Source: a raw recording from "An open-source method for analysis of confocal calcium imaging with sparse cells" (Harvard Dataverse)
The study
The authors propose a way to analyse calcium imaging with TrackMate, a Fiji plugin, to track neurons and extract their fluorescence. The recordings are material for that method.

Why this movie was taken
It follows neurons in the head of a live three-day-old Drosophila larva, held in PBS between slide and coverslip. Ir21a-Gal4 drives the calcium indicator GCaMP6m (green, brighter with more calcium) in dorsal organ neurons the authors call cool neurons. The body outline and diffuse signal are probably autofluorescence. Single panel, 65 frames about 2.5 s apart, 0 to 160 s; no printed clock, pixel size and z spacing unknown. Logged temperature: 29.3 C until 30 s (frame 13), then cooling to 10.5 C at 60 s (frame 25), held at 10.6-12.0 C until 120 s (frame 49), then rewarming to 28.3 C at 150 s (frame 61); not logged afterwards. The pairing of log and movie is inferred; alignment is good to about one frame. Each frame averages 16 z planes, so cells at different depths can overlap; smoothed, fixed contrast, no motion or bleaching correction.

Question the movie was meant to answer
Does fluorescence in these neurons change during the temperature protocol, and if so when and in which cells?

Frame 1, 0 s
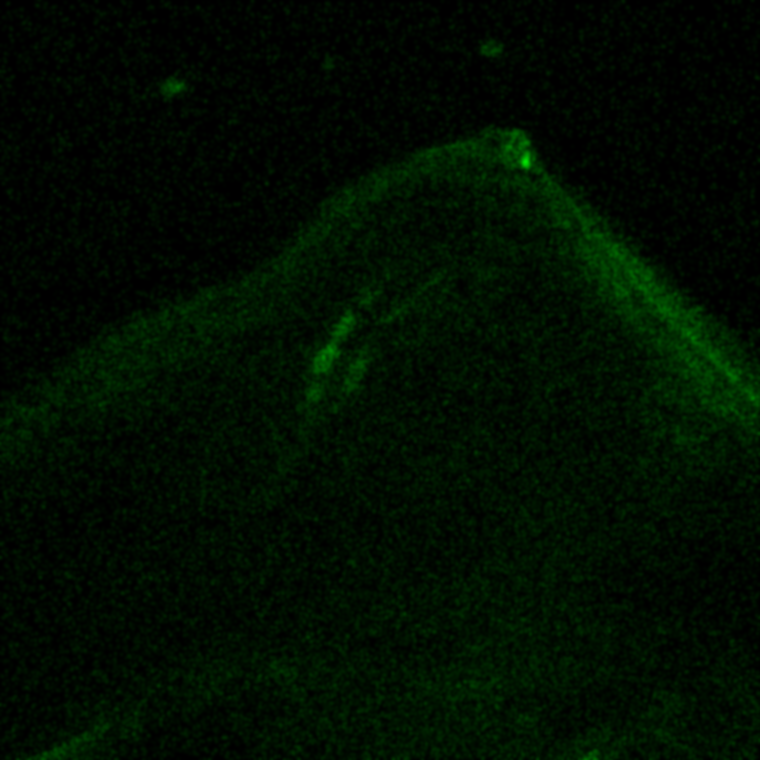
The dorsal organ's cool neurons are close to rest in a warm head that is not yet cooling. In other work, each larval dorsal organ ganglion holds three Ir21a-Gal4 cells (PMC4851551), two A-type and one B-type (PMC11459462). The soma sits in a ganglion beneath the cuticle and an axon carries spikes back to the brain. The dendrite runs forward but forms a membrane-rich bulb inside the larva, just beneath the sensory organ (PMC4851551; PMC12169854). Ir21a, with the co-receptors Ir25a and Ir93a, is required for their cooling response: falling temperature depolarizes them and calcium enters, while warming quiets them. The larva uses this signal to avoid cold.

Here, at about 29 °C, GCaMP6m is dim but visible in a small cluster of elongated patches deep in the head, probably two or more somata with the bases of their processes; projected depths prevent a firm count. A faint strand running forward toward the head tip is probably a dendrite. This fits low resting calcium, though one frame cannot separate calcium from indicator amount, and A-type cells in other work already respond at about 32 °C on a cooling ramp (PMC11459462), so some tonic activity at 29 °C is possible. The bright spot at the tip is more probably autofluorescent cuticle than a cool-cell ending.

Cooling begins at 30 s, followed by a cold hold and rewarming. The protocol can test whether the cells report falling temperature, sustained cold, or both.

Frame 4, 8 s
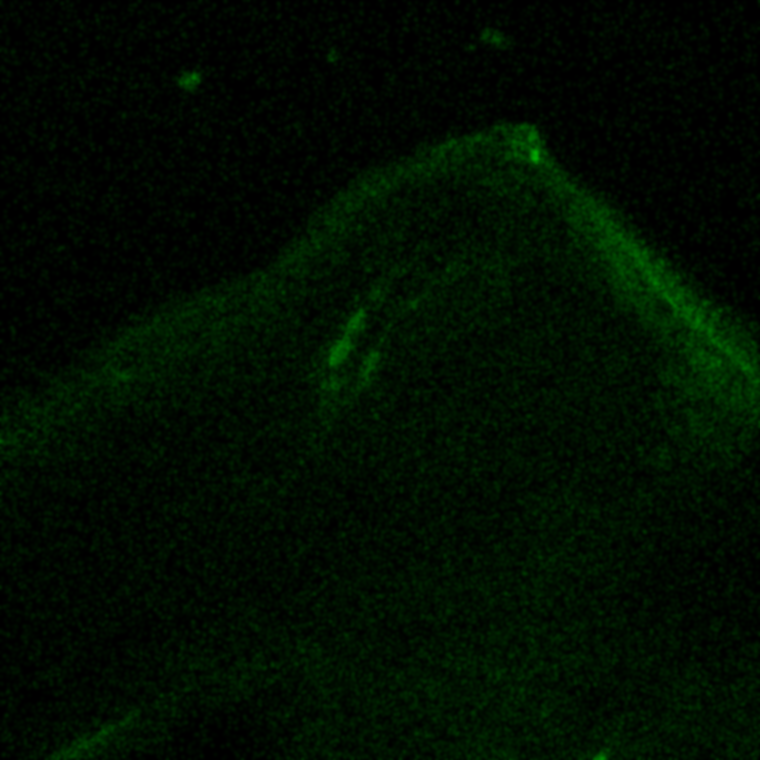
The cool neurons remain at rest, as expected while the temperature holds near 29 °C and nothing is activating the cooling receptors. GCaMP6m stays dim in the same paired elongated patches, with no rise that outlasts the flicker between frames, so no calcium response is visible. This steady period gives a baseline for judging the later cooling, though slow sampling and the indicator's kinetics could hide brief or sparse spiking.

The neurons and the head tip shift together by a small amount, and some particles in the surrounding fluid move in a similar direction. Drift of the preparation therefore explains much of the movement, although a weak contraction of the larva's head muscles could add to it. The probable dendrite becomes harder to follow and the rear patch looks more diffuse. With the somata otherwise unchanged, a slight change in depth or tilt is a likelier cause than calcium leaving these compartments.

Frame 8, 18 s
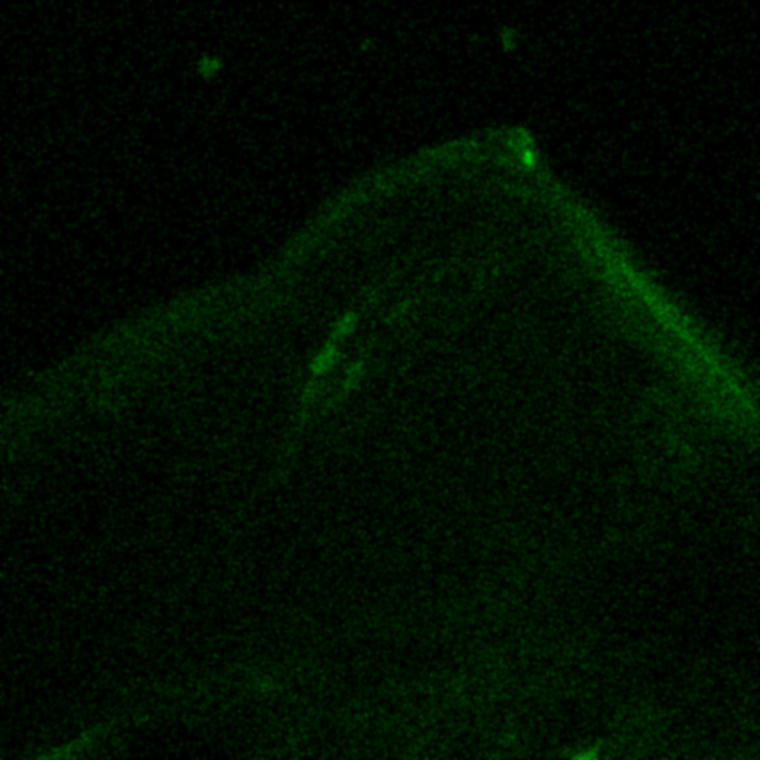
The cool neurons are still at rest, with the temperature near 29 °C. GCaMP6m in the paired patches shows no sustained rise, extending the warm baseline.

What moves is the tissue around them. The neurons barely shift until 15 s, then slide rearward within one frame, farther than the head tip does, while particles in the fluid go the other way. Uniform drift cannot produce this, so I would revise the earlier emphasis on drift: a brief pull by head or pharyngeal muscles, or a shift of internal pressure, is more likely, though no muscle is visible.

As the tissue shifts, a faint strand appears behind the somata, leading away from the tip, probably axons heading toward the brain. Faint strands also run forward, probably dendrites, which fits the bipolar layout. Their appearance most likely reflects a change in depth or tilt, since the somata do not brighten with them.

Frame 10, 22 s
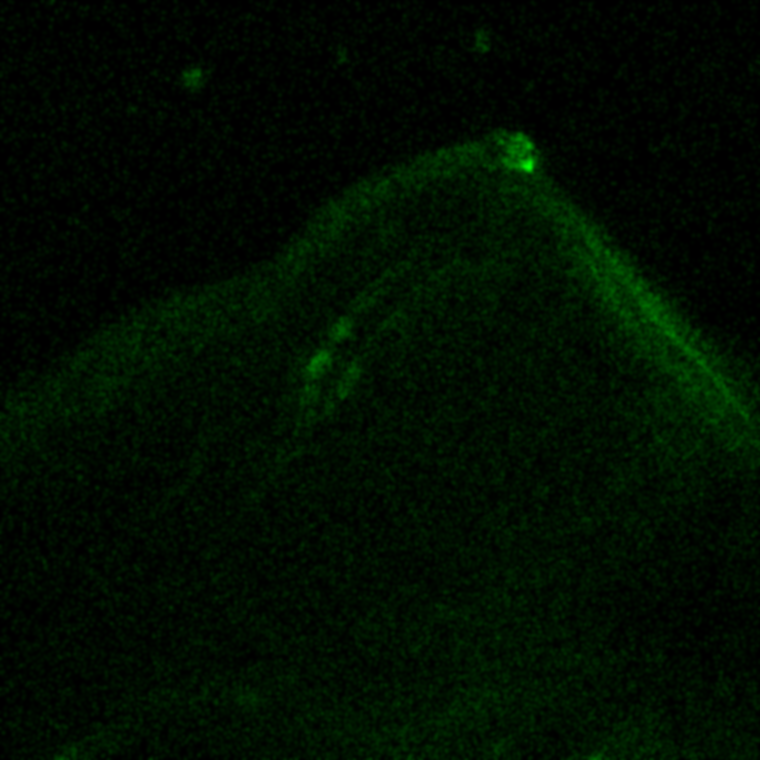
The cool neurons are still at rest at about 29 °C: GCaMP6m in the somata stays close to its earlier level, so this last stretch before cooling adds to the baseline. The cluster is easier to resolve, because the two brightest patches, previously almost joined, now have a dark gap between them, with a dimmer patch alongside. These are probably three separate somata, matching the number known from other work, though a fainter patch behind them keeps the count uncertain.

The head probably continues to tilt or shift in depth. The rearward strand fades while two faint strands curving forward become clearer, which supports the reading of dendrites heading for the sensory organ. At the tip, the bright spot grows over successive frames into a textured cluster, probably a sensory organ or its cuticle entering the imaged volume. Calcium entry into sensory endings there is less likely, since the somata do not brighten with it and cooling has not begun.

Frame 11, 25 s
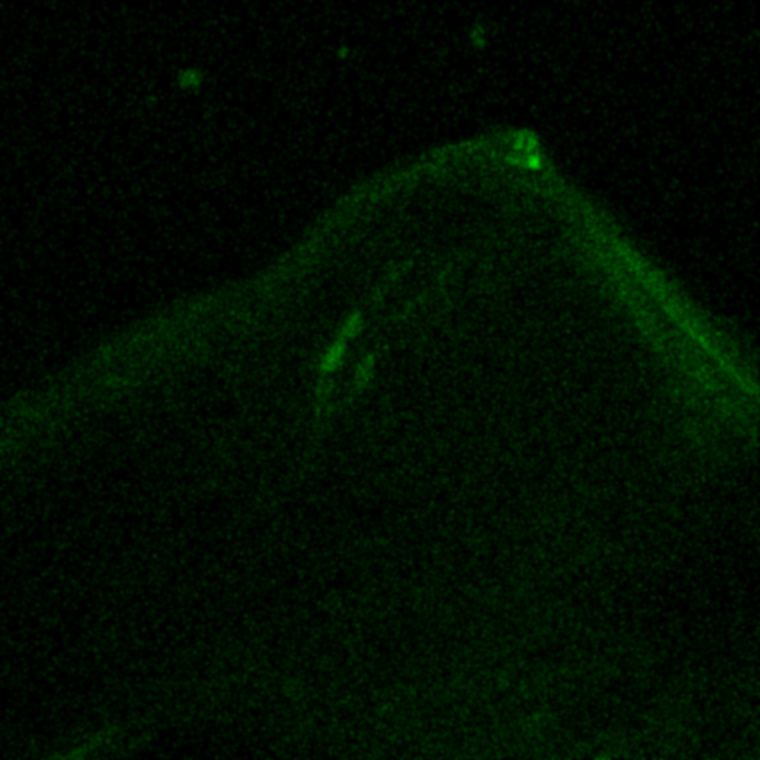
The cool neurons remain at rest just before cooling, while the tissue holding them slides forward again. The somata move toward the head tip farther than the tip itself moves, and particles in the fluid barely shift, so the tissue is deforming and not simply drifting with the preparation. This partly reverses the earlier rearward slide and probably reflects recoil after a muscle pull or a change in internal pressure, though neither is visible.

GCaMP6m now joins the two brightest patches into one continuous streak, without a clear brightening beyond the usual flicker. Tilt, overlap in depth, or movement while the planes were being collected explains this better than calcium entry. The streak could still be two somata lying end to end, the forward one perhaps a third cool neuron, or one soma and the base of its dendrite. The forward strands travel with the cluster, supporting their identity as dendrites. Later calcium changes must be judged against this movement.

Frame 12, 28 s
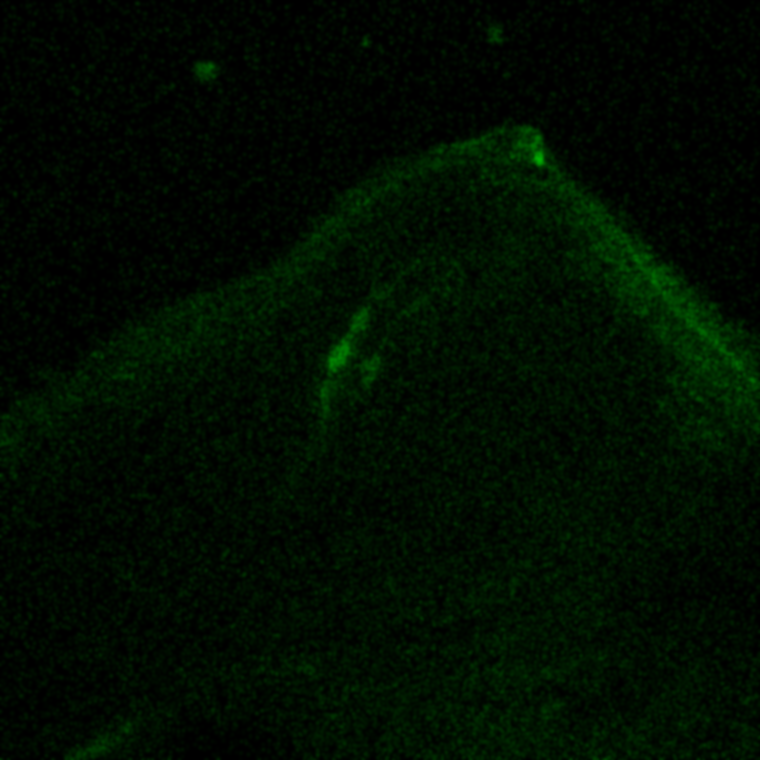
The cool neurons may begin to stir in the last frame before logged cooling, with the head near 29 °C. GCaMP6m in the brighter soma rises to about a third above its average over the preceding 25 s, more than its earlier flicker, while the dimmer soma alongside stays level. This could be the first calcium entry, because temperature log and movie are aligned only to about a frame, or a better-focused soma. One frame cannot decide.

The head is probably tilting back. A strand behind the joined streak is clearer and leads away from the tip, while the forward dendrites fade and the textured cluster at the tip shrinks to its brightest spot. This reverses the 22 s change, and such opposite changes at the two ends fit a tilt or depth shift better than calcium moving between compartments. The strand's close alignment with the streak strengthens its reading as an axon, perhaps a bundle.

The somata and tip shift only slightly, whereas particles in the fluid travel more than twice as far, so the fluid is flowing past the head. Whether head movement drives that flow cannot be seen.

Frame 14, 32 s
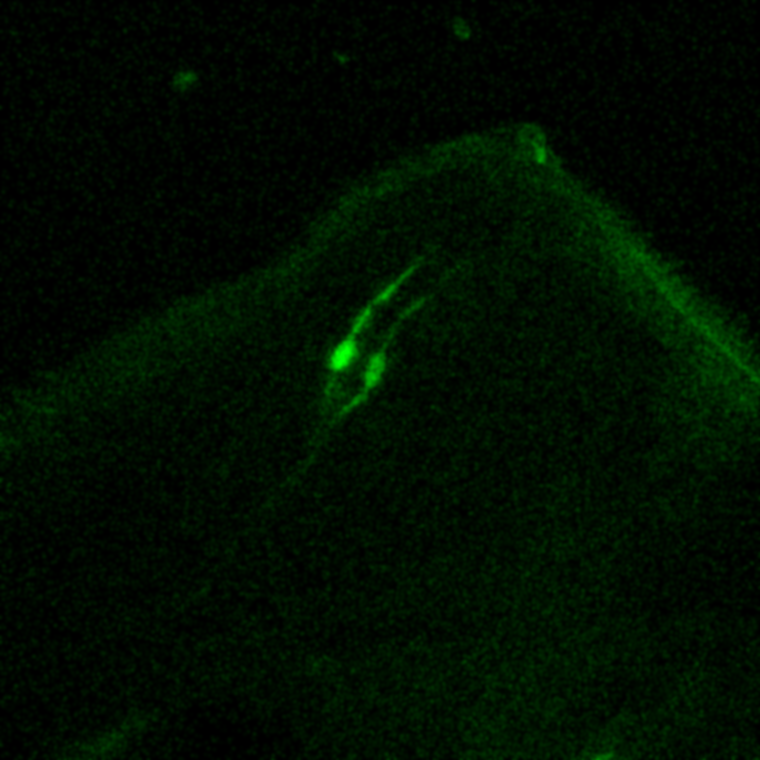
The cool neurons switch on as cooling begins. Falling temperature has probably opened the Ir21a-dependent receptor channels, depolarizing the cells and letting calcium in, in part perhaps through voltage-gated channels. At 30 s GCaMP6m jumps in one soma and its dendrite; by 32 s the neighbouring soma has followed, less brightly. The cuticle and tip do not brighten and the somata barely shift, so movement or focus alone is an unlikely cause. The log has hardly left 29 °C. In other work A-type cool cells respond at about 32 °C on a cooling ramp and B-type cells at about 26 °C (PMC11459462), so these two are probably A-type, and their low signal during the steady 29 °C suggests that the fall itself matters, not only the level. Alignment is good only to about a frame.

In the second cell the axon brightens before the soma, perhaps because calcium rises faster in a thin process, though a depth change could contribute. The two axons converge into a strand leading toward the brain, confirming the bipolar layout. Two cells clearly respond. The forward patch of the streak roughly doubles together with the soma behind it and then levels off, so it could be that cell's dendrite base, or a third soma overlaid by the lit dendrite.

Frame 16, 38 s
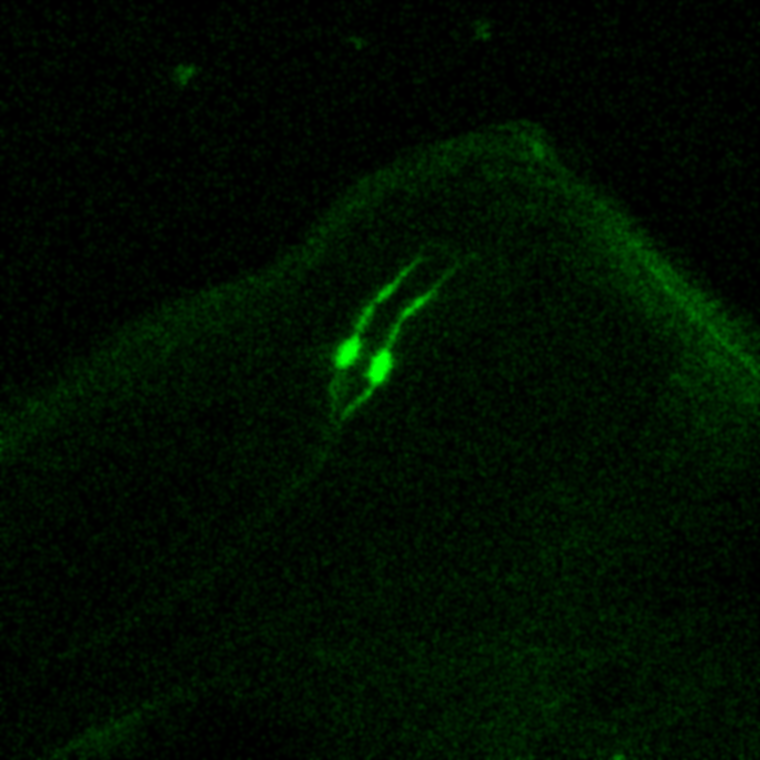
The second cool neuron now catches up with the first as cooling continues, so both cells are strongly active early in the ramp. GCaMP6m in its soma climbs steadily from 32 to 38 s until it is as bright as its neighbour's, and its dendrite lights up farther toward the head tip, consistent with cold-evoked depolarization and calcium entry throughout the cell. The lag of a few seconds could mean a higher threshold or slower calcium build-up.

The first soma stays bright and is partly clipped by the display, hiding any further rise. Its dendrite looks slightly dimmer by 38 s, perhaps through early adaptation or a depth change. Both dendrites show a swelling partway along, probably the dendritic bulb or the swollen segment next to it. In other work the bulb is rich in Ir25a (PMC4851551) and lies just past the ciliary constriction, next to a swollen inner dendrite (PMC12169854), so this is probably where cold is sensed.

The shared axon strand sharpens at 35 s, then fades farther back. With the tip spot also fading, tilt probably contributes, but cannot explain the second soma's steady rise. No third soma brightens on its own, although the head should by now have passed the roughly 26 °C at which B-type cool cells respond.

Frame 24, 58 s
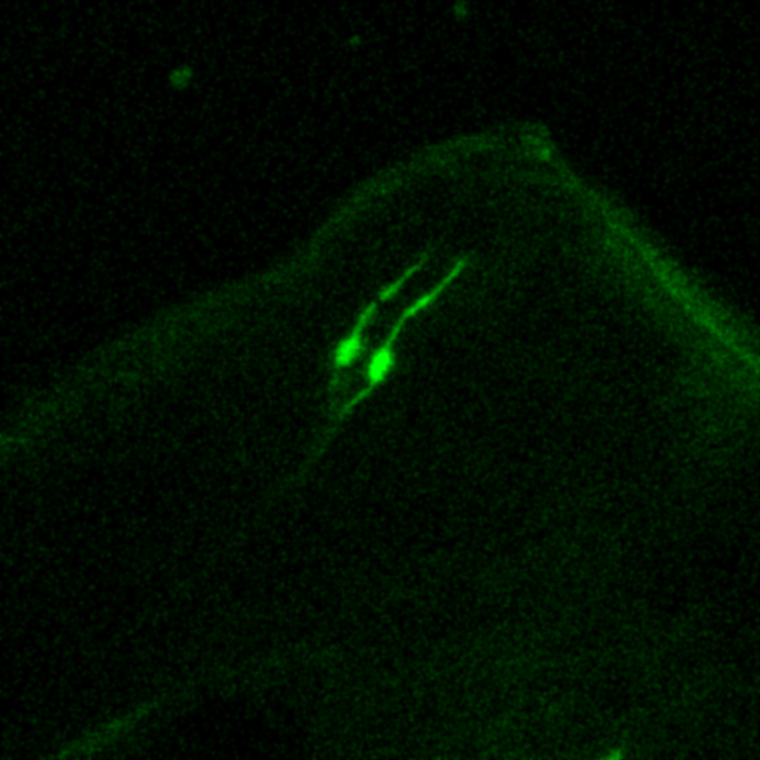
Both cool neurons stay strongly active while cooling continues, and diverge only slightly. GCaMP6m remains at the display limit across most of the soma with the brighter axon, so a rise or fall there would be hidden. Its dendrite brightens farther toward the head tip by 45 s and stays bright, although a depth shift could contribute. The neighbouring soma holds a plateau and ends, by 58 s, about a tenth below its 38 s peak, with an interior that is no longer uniformly bright. Both somata hardly move, so a small real decline is possible, perhaps partial adaptation through channel desensitization or calcium clearance outpacing entry. A change in depth or bleaching could equally account for so small a drop.

That neighbour's dendrite develops a gap just behind its swelling. This could be a narrow junction before a sensory segment, such as the ciliary constriction described in other work (PMC12169854), or a stretch leaving the imaged depth. The shared axon strand also loses its far end, which may reflect depth or falling axonal calcium. Neither cell has returned to rest, so the response has outlasted cooling onset.

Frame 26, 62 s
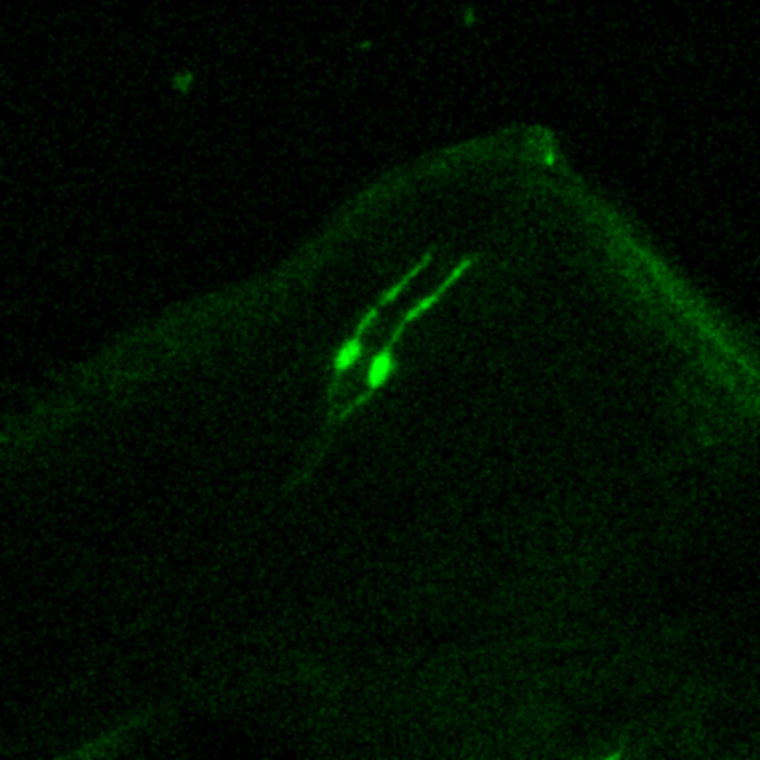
Both cool neurons are still strongly active as cooling gives way to the cold hold at about 10.5 °C. The fall in temperature that probably opened their channels has just stopped, but GCaMP6m stays near the display limit in one soma and well above rest in its neighbour, which shows no further decline beyond flicker. Only one frame follows the end of the ramp, and calcium clearance and the indicator's own decay take seconds, probably longer in the cold. Persistence now therefore cannot show that the cells encode steady cold.

In the brighter cell, the axon and the dendrite base dim at 62 s. Thin processes can clear calcium faster than a soma, so this could be an early decline, but the tip spot sharpens in the same frame and tilt could also explain it. The other dendrite's gap fills in at 60 s and only narrows again by 62 s, so the complete break at 58 s was probably mostly a depth effect, although a thin junction may remain.

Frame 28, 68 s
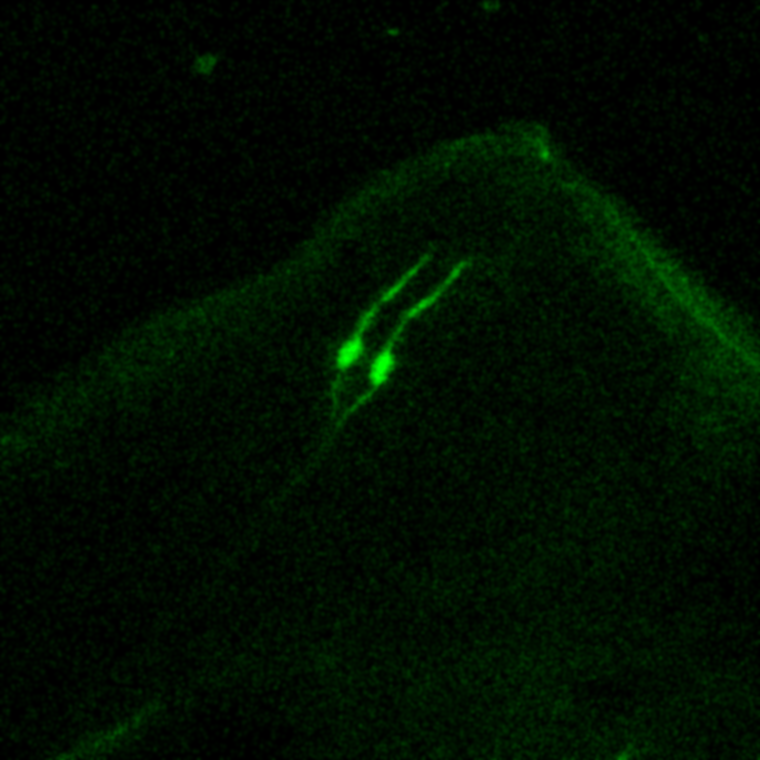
The cooler phase now begins to show in the more active cool neuron: its calcium probably starts to fall once the temperature stops dropping, as expected if the receptors respond partly to cooling itself. GCaMP6m had filled its soma near the display limit at 62 s; the bright core breaks up by 65 s and by 68 s the soma is more than a tenth dimmer, though still far above rest. The dimming starts before the head outline visibly changes and continues in both frames, which favours reduced calcium entry with continuing clearance, but a depth change cannot be excluded over two frames. The neighbouring soma falls only slightly, so the two cells become similar again.

By 68 s the head flank bends and the tip spot fades, while both axons become clearer where they converge and the neighbour's dendrite becomes nearly continuous. Tilt probably explains these changes. The axon dimming I noted at 62 s was therefore more likely depth than early calcium decline.

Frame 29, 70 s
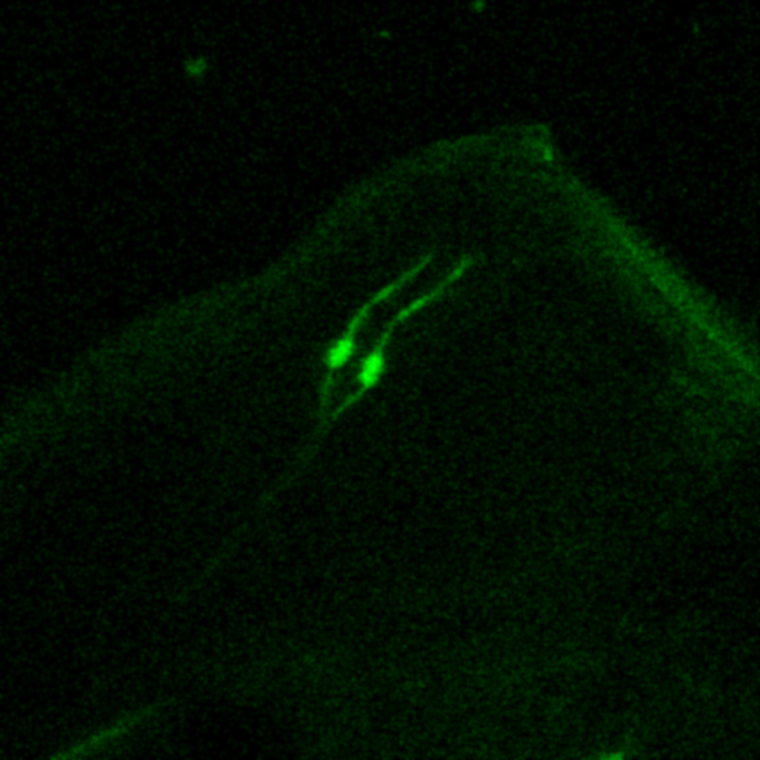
Both cool neurons keep their calcium well above rest ten seconds into the cold hold, but the more active cell goes on declining. GCaMP6m in its soma falls a little further at 70 s, the third successive drop since cooling stopped, and is now nearly a fifth below its level at the end of the ramp; clipping at the display limit earlier means the true fall may be larger. The neighbour has lost less than a tenth. This fits partial adaptation once the fall in temperature ends, with some cold-driven calcium entry persisting, although slow clearance and slow indicator decay at about 10.5 °C could also hold the signal up.

The somata also shift sideways together, while the visible forward ends of their dendrites and the head tip barely move, so the dendrites bend more sharply between them. This could mean that the dendrites are tethered toward the sensory organ while the ganglion moves with softer tissue. Because the planes of one frame are collected at different moments, a jerk partway through could also displace the somata and not the dendrite ends. The head flank indents further, consistent with muscle pull or a pressure change. The shared axon strand can now be followed farther toward the brain, more likely through tilt than new axonal calcium, since the somata do not brighten.

